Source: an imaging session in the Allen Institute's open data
# Somatostatin cells at the top of visual cortex differ in what they like, and answer slow motion sooner than fast

Somatostatin (Sst) interneurons are often pictured as a chorus. Each is thought to pool the output of many excitatory neighbours, so that all of them swell together when a large, strong pattern fills the visual field. In this mouse, sixteen Sst-labelled cells near the surface of primary visual cortex behaved differently. Each had reproducible preferences, but the preferences of any two were unrelated on average. Only one closely fitted the usual portrait. Another answered mainly faint gratings, two were suppressed by most gratings, and one was most active after a grating had gone.

What most cells shared was an early bias towards slow motion. Slowly drifting gratings raised the group's activity within a quarter of a second. Fast gratings first quietened six cells and then gradually recruited six others. If these cells inhibit their neighbours as Sst cells normally do, the speed of a pattern affects when that inhibition arrives and which cells supply it.

## The circuit and the experiment

From other work, many Sst cells in the upper cortex are Martinotti cells, which inhibit the dendrites of pyramidal neurons. Their excitatory inputs start weak and strengthen during a train of spikes, so they tend to respond late (J Neurosci 2023, PMC10601374). They inhibit, and are inhibited by, interneurons that express vasoactive intestinal peptide (VIP). With similar gratings, deeper Sst cells in layer 4 responded at high contrast with weak selectivity for orientation, while VIP cells responded at low contrast (Millman and colleagues, 2020, PMC7591255).

Here a head-fixed female mouse, nearly six months old, watched a screen for an hour with no task or reward. Her Sst-lineage cells carried the calcium indicator GCaMP8s and the light-gated excitatory channel ChRmine. They were imaged 43 times a second in a field 400 µm wide. She saw 1,093 gratings and 27 blank trials, each lasting two seconds with one second of grey between. The gratings drifted in eight directions. Either their contrast varied from 5 to 80% at one cycle per second (1 Hz), or their drift rate varied from 1 to 15 Hz at 80% contrast. That made 72 different stimuli. Both series were repeated after six minutes of grey. Below, "slow" means 1–2 Hz and "fast" means 8–15 Hz, both at 80% contrast.

The findings come from a plane nominally 75 µm deep, probably near the border of layers 1 and 2. Of 20 candidate cell bodies there, 16 produced calcium events, and all 16 distinguished among the stimuli. A second plane at 375 µm was too dim and unstable for a comparison of layers.

Responses are given as a percentage of each cell's resting brightness, measured from its average level during the long grey period. Times refer to the grating's appearance, which the display's frame count and the cells' responses both place one second before the logged time.

## 1. Neighbouring cells have unrelated preferences

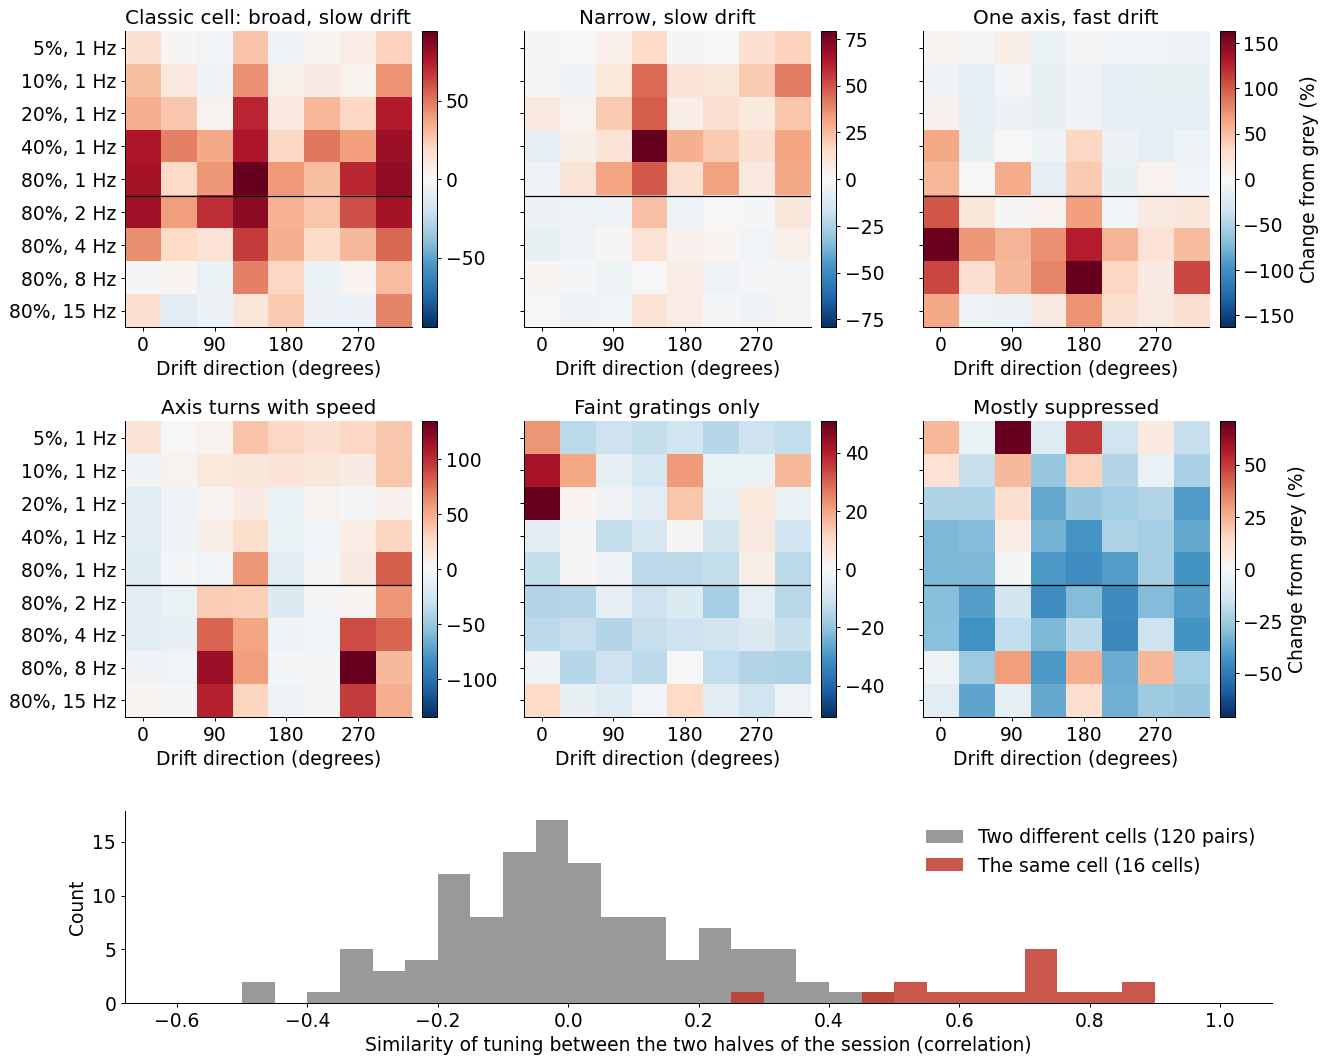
The maps show six cells, with red for activity above the grey level and blue for activity below it. A cell's pattern across the 72 stimuli repeated well between the two halves of the session, with a median correlation of 0.70. The same comparison between different cells averaged 0.00. Similarity was unrelated to distance, and two cells 19 µm apart had a tuning correlation of about −0.2. The eight brightest cells were no more alike than the rest, so noise does not explain the disagreement.

Most cells were fairly selective. The median cell exceeded half of its best response for only about five of the 72 stimuli. Its lifetime sparseness was 0.70, on a scale where zero means equal responses to everything and one means a response to a single stimulus. Noise inflates both measures somewhat. On held-out trials, turning the best grating through a right angle typically cut the response to about 30%. Together the 16 cells identified the direction of a single strong grating 51% of the time, against 12.5% by chance. Even at 5% contrast they managed 29%.

Nine cells grew more active with contrast, four grew less active, and three showed no overall trend. These effects only partly cancelled. In its first half second a 1 Hz grating at 80% contrast raised the population mean to 13%, against 4% on blank trials. Over the whole two seconds the figures were close, 7.6 and 6.2%, but gratings also darkened the tissue, as described below. Allowing for that, the grating led by about six points.

The probable mechanism is selective input. Cells that all averaged the same local population would have similar, broad tuning. Five cells even pulsed strongly in step with the stripes of a 1 Hz grating, a rhythm that wide pooling should smooth away. These cells may be dominated by small and different sets of excitatory partners, sharpened by a threshold for firing or by inhibition. Their connections were not measured.

## 2. One cell swells slowly, while most give brief events

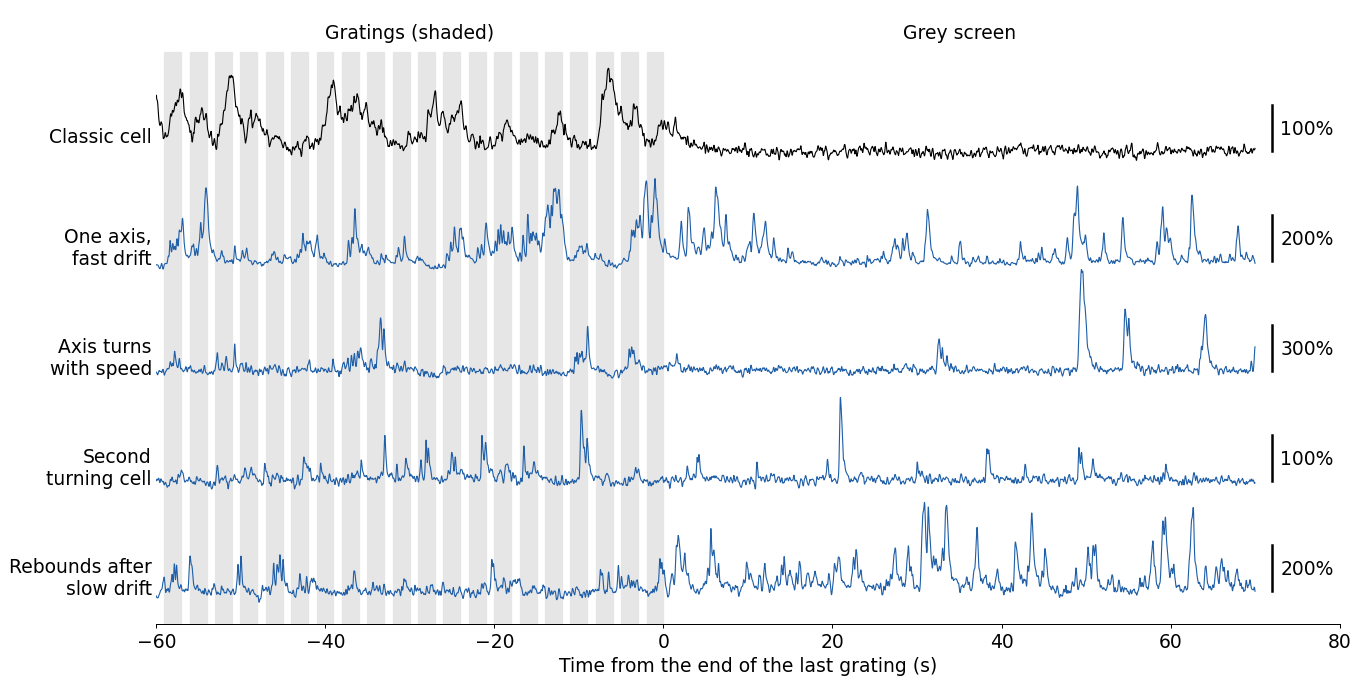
The top trace belongs to the cell that fitted the usual portrait, called the classic cell here. It responded to all eight directions, though unequally. Its average response climbed from 8% at the lowest contrast to 54% at 40% contrast, where it saturated. It took 0.77 s to reach half of its peak and was still rising when the grating ended. It preferred slow drift, giving 63% at 1 Hz and 9% at 15 Hz. On the grey screen it was nearly silent, with 0.5 events a minute against 16 during gratings.

Most of its neighbours had a different texture. The classic cell's events lasted 1.1 s at half height, and one other bright cell had similarly long fluctuations. In the remaining six bright cells, where events could be measured well, they lasted about 0.3 s. A typical event doubled the cell's brightness, and the largest one percent raised it about fivefold. These six cells kept working on the grey screen, at a median of 6 events a minute against 15 during gratings. On grey their events were only mildly clustered, with intervals about 1.2 times as variable as those of a random process.

The cells also fluctuated almost independently. Their trial-to-trial variations correlated at 0.05 on average, or 0.11 with the background glow left in. On the grey screen the correlation was 0.02. At a typical moment one or two of the 16 were detectably active. Five or more were active together 2–3% of the time, twice the chance rate but still rare.

The slow swell fits sustained firing driven by strengthening synapses. The brief events probably reflect short bursts of spikes. Sst cells comprise several molecular subtypes, and inhibitory subtypes differ in their activity in the living cortex (Bugeon and colleagues, 2022, PMC9279161). That the two textures mark two subtypes is a guess, since differences in calcium handling could also produce them.

## 3. Slow drift acts early, while fast drift quietens some cells and recruits others late

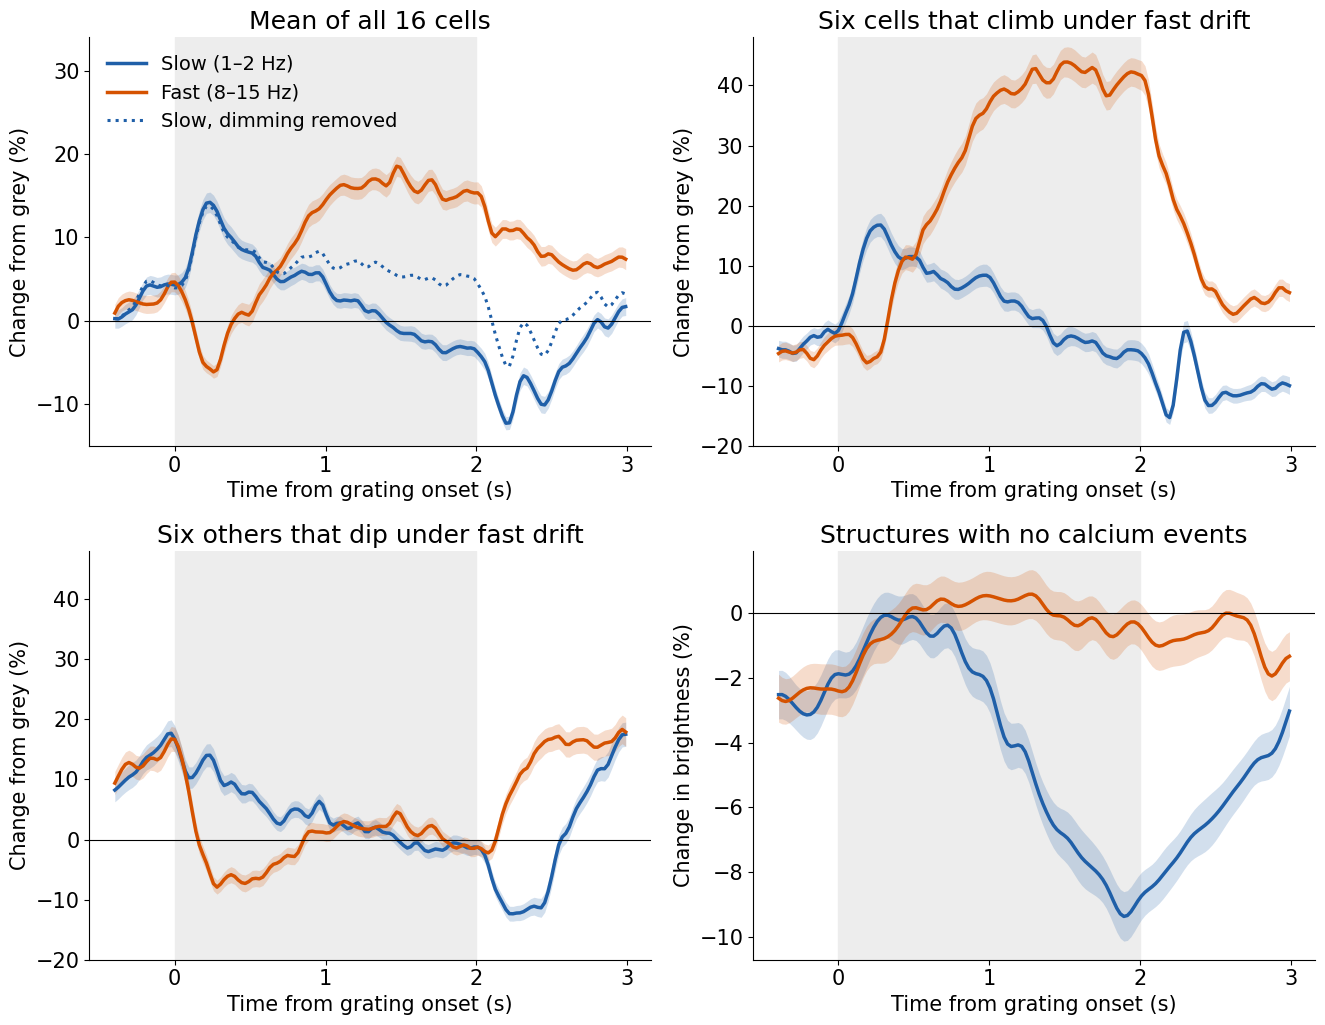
Slow and fast gratings initially pushed the population in opposite directions. Under slow drift the mean peaked at 14% after 0.21 s. Under fast drift it fell to −7% at 0.28 s, overtook the slow response at about 0.65 s, and reached nearly 20% at 1.5 s. The reversal appeared in both halves of the session, and 4 Hz already behaved as fast.

Twelve of the 16 cells were significantly more active under slow than fast drift in the first half second, and none significantly favoured fast drift. The early peak needed a strong pattern. It was absent at contrasts up to 20% and clear at 40 and 80%.

The dip and the climb under fast drift came largely from different cells. Six cells, the same six in each half of the session, barely dipped and then climbed to about 40%. They rose halfway in 0.5–0.7 s, against about 0.1–0.2 s for their smaller response to slow drift, so the indicator cannot explain the delay. Six others, mostly still active from the preceding gap, fell from 14 to −6% and on average recovered only to the grey level. On blank trials their mean instead rose to 20%, so the dip was more than the fading of earlier activity. The remaining four changed little. Time courses were therefore only loosely shared, correlating at 0.24 between cells against 0.89 for the same cell across halves.

A plausible mechanism is a race between excitation and inhibition. A strong, slow grating may launch a volley of excitation large enough to drive many of these cells at once. A fast grating may at first favour the interneurons that inhibit them, with excitatory synapses later strengthening enough to prevail in only some cells. The race is a hypothesis, and the delay could also be inherited from the cells' inputs.

## 4. Slow gratings darken the tissue

The last panel above follows seven fluorescent structures that showed no calcium events. They dimmed during slow gratings, beginning a little under a second after onset and reaching their darkest at about two seconds. The loss averaged 7%, and reached 18% in one bright spot. It fell steadily with drift rate, from about 10% at 1 Hz to 3% at 4 Hz and nothing at 15 Hz. Faint structures in the deep plane dimmed as well.

The likely cause is blood. Widening vessels absorb more light, and gratings are known to dim even an activity-independent fluorescent protein in mouse visual cortex (Yogesh and colleagues, 2025, PMC12119086). Vessels were not measured here, and a stimulus-linked movement of the tissue remains possible. If blood is the cause, the vessels shared their preference for slow patterns with the classic cell and the population's early peak, and barely registered the late climb under fast drift.

The slow response's late fall below the grey level is therefore probably optical. With the dimming removed, it settles at about 5%, against 15% for fast drift. Fifteen cells appear to favour fast drift in the last half second, but only ten do so once dimming is allowed for. If the cells dimmed twice as much as the reference structures, the late difference in the population mean would vanish. The early difference, and the late climb under fast drift, would remain.

## 5. A cell's preferred orientation can depend on speed

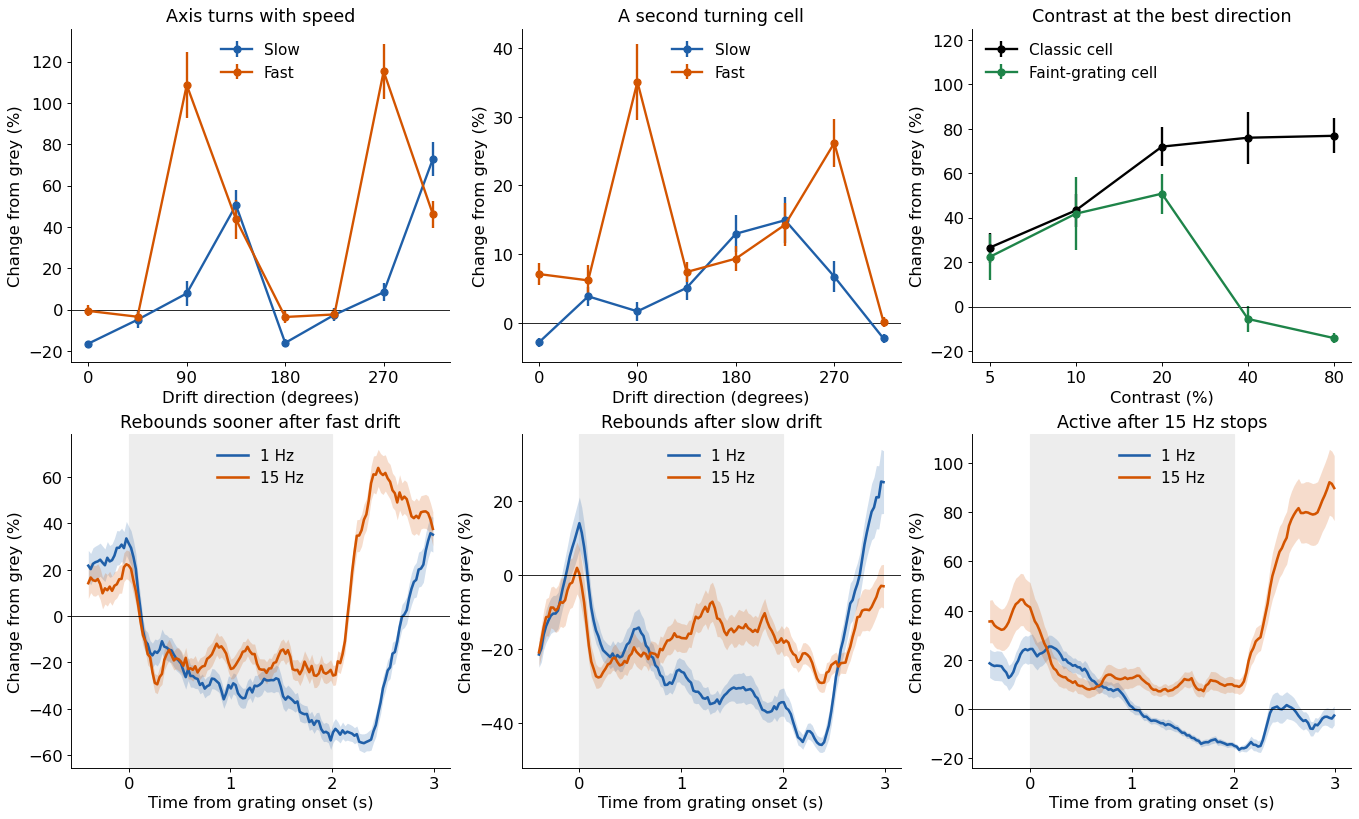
Ten cells had a measurable preferred axis under both slow and fast drift. In seven of them the axis moved significantly, by a median of 23 degrees. Six moved by 12 to about 40 degrees, and one that barely responded to strong gratings moved by 82. The other three showed no detectable shift.

The first two panels show the clearest cases. Under slow drift one cell responded to the two directions of an oblique axis, at 50 and 73%, and gave only 8% to the axis 45 degrees away. Under fast drift that neglected axis became its best, at 109 and 115%, while the oblique responses stayed near 45%. The second cell likewise kept its old response and gained a larger one, on the same new axis as the first. Under fast drift ten cells favoured horizontal and vertical stripes, which gave a population mean of 15% against 5% for oblique ones. Under slow drift the figures were 4 and 2%.

The population's signal for direction therefore depended on speed. A readout trained on slow gratings identified the direction of new slow gratings 67% of the time, but of fast gratings only 19% of the time. In the reverse test the figures were 56% and 24%. Part of this loss arises simply because different cells are active at different speeds.

Adding a new peak while keeping the old one suggests two sets of inputs, the faster one biased towards horizontal and vertical. Orientation preference in mouse visual cortex is known to shift with stripe width (Pattadkal and colleagues, 2018, PMC6179374), so the cells could also inherit such shifts. Because the favoured axes are those of the screen, its edges or its rendering of fast motion could contribute, as could eye movements. The first cell's new peak was already present at 4 Hz, which argues against a fault confined to the fastest gratings.

## 6. Some cells signal faint patterns, or the end of a pattern

One cell responded mainly within a window of contrast. In its best direction it gave 22, 42 and 51% at contrasts of 5, 10 and 20%, roughly following the classic cell. At 40% contrast its response collapsed to −6%, and at 80% it was −14%. The collapse occurred in both halves of the session and was too large for dimming to explain. It came at the same contrast at which the population's early peak appeared. This resembles the published behaviour of VIP cells more than that of Sst cells. The cell may receive sensitive excitation that is overruled by inhibition with a higher threshold.

Two other cells were suppressed by most strong gratings, on average to 26 and 19% below their grey level. Their activity fell within the first half second, before the tissue darkened, and returned in the gaps between gratings. The return depended on what had just been shown. One cell recovered halfway in 0.22 s after a 15 Hz grating but needed 0.66 s after a 1 Hz grating. The other overshot its grey level only after slow gratings.

A fourth cell responded mainly to the end of very fast motion. It stayed near 10% during a 15 Hz grating, then rose to an average of 82% between half a second and a second after the screen turned grey. After a 1 Hz grating the same measure was −4%. This after-response was present in both halves of the session, but grew from 25% to 133%.

For at least a second, then, these cells carry a trace of the speed of a vanished pattern. Release from inhibition could produce it, as could an after-response inherited from earlier in the visual pathway. Neither the short grey gaps nor the blank trials are a time of rest for this circuit.

## 7. Response strength wanders while preferences hold

Eleven of the 16 cells responded more strongly to their best stimuli in the second half of the session, and eight at least doubled. The classic cell went the other way, from 98 to 71%. The plane ended less than 1 µm from its starting depth, yet four of the event-free structures more than doubled in brightness over the hour. The cells' own resting brightness differed between halves by a fifth at most, too little to explain their growth. The after-response to 15 Hz averaged about 320% for two minutes when fast gratings returned in the last series, and about 90% thereafter.

Changing arousal is a reasonable guess, as is a cumulative effect of the laser, and adaptation may explain the subsiding. Running is known to increase the visual responses of Sst cells (Pakan and colleagues, 2016, PMC5030095), but this session cannot test that. The wheel read exactly zero for 61 minutes and then about 54 cm/s for the final 97 seconds, so it may have been stuck or its sensor silent. During those last 31 gratings the mean response was 8.8%, against 9.2% earlier in the same series. Because stimuli were shuffled within each series, slow changes of state are unlikely to have created the preferences or the timing differences.

## What this suggests about the circuit

In this one field, Sst-labelled cells formed a set of nearly independent channels, each favouring its own combination of direction, contrast and speed. Their summed activity came early for slow patterns and late for fast ones, although fewer than half of the cells did both. If their targets are equally specific, dendrites near the cortical surface could receive inhibition matched to particular stimuli. If each dendrite pools many such cells, much of the selectivity would cancel and the timing would remain.

The main uncertainty is identity. These cells are defined by a genetic label, and their sharp tuning and brief events would also suit excitatory neurons. The same Sst driver line labels some fast-spiking interneurons, although only about 2–3% of labelled cells in the upper layers of visual cortex with a different reporter (Hu and colleagues, 2013, PMC3857604). The imaging laser may also have excited the cells through ChRmine, whose spectrum overlaps its wavelength (Neurophotonics 2026, PMC12831606), and the mouse may have been in a state that favoured weak, independent activity. Molecular identification of these same cells would help show whether the classic cell is really the exception among the most superficial Sst neurons.

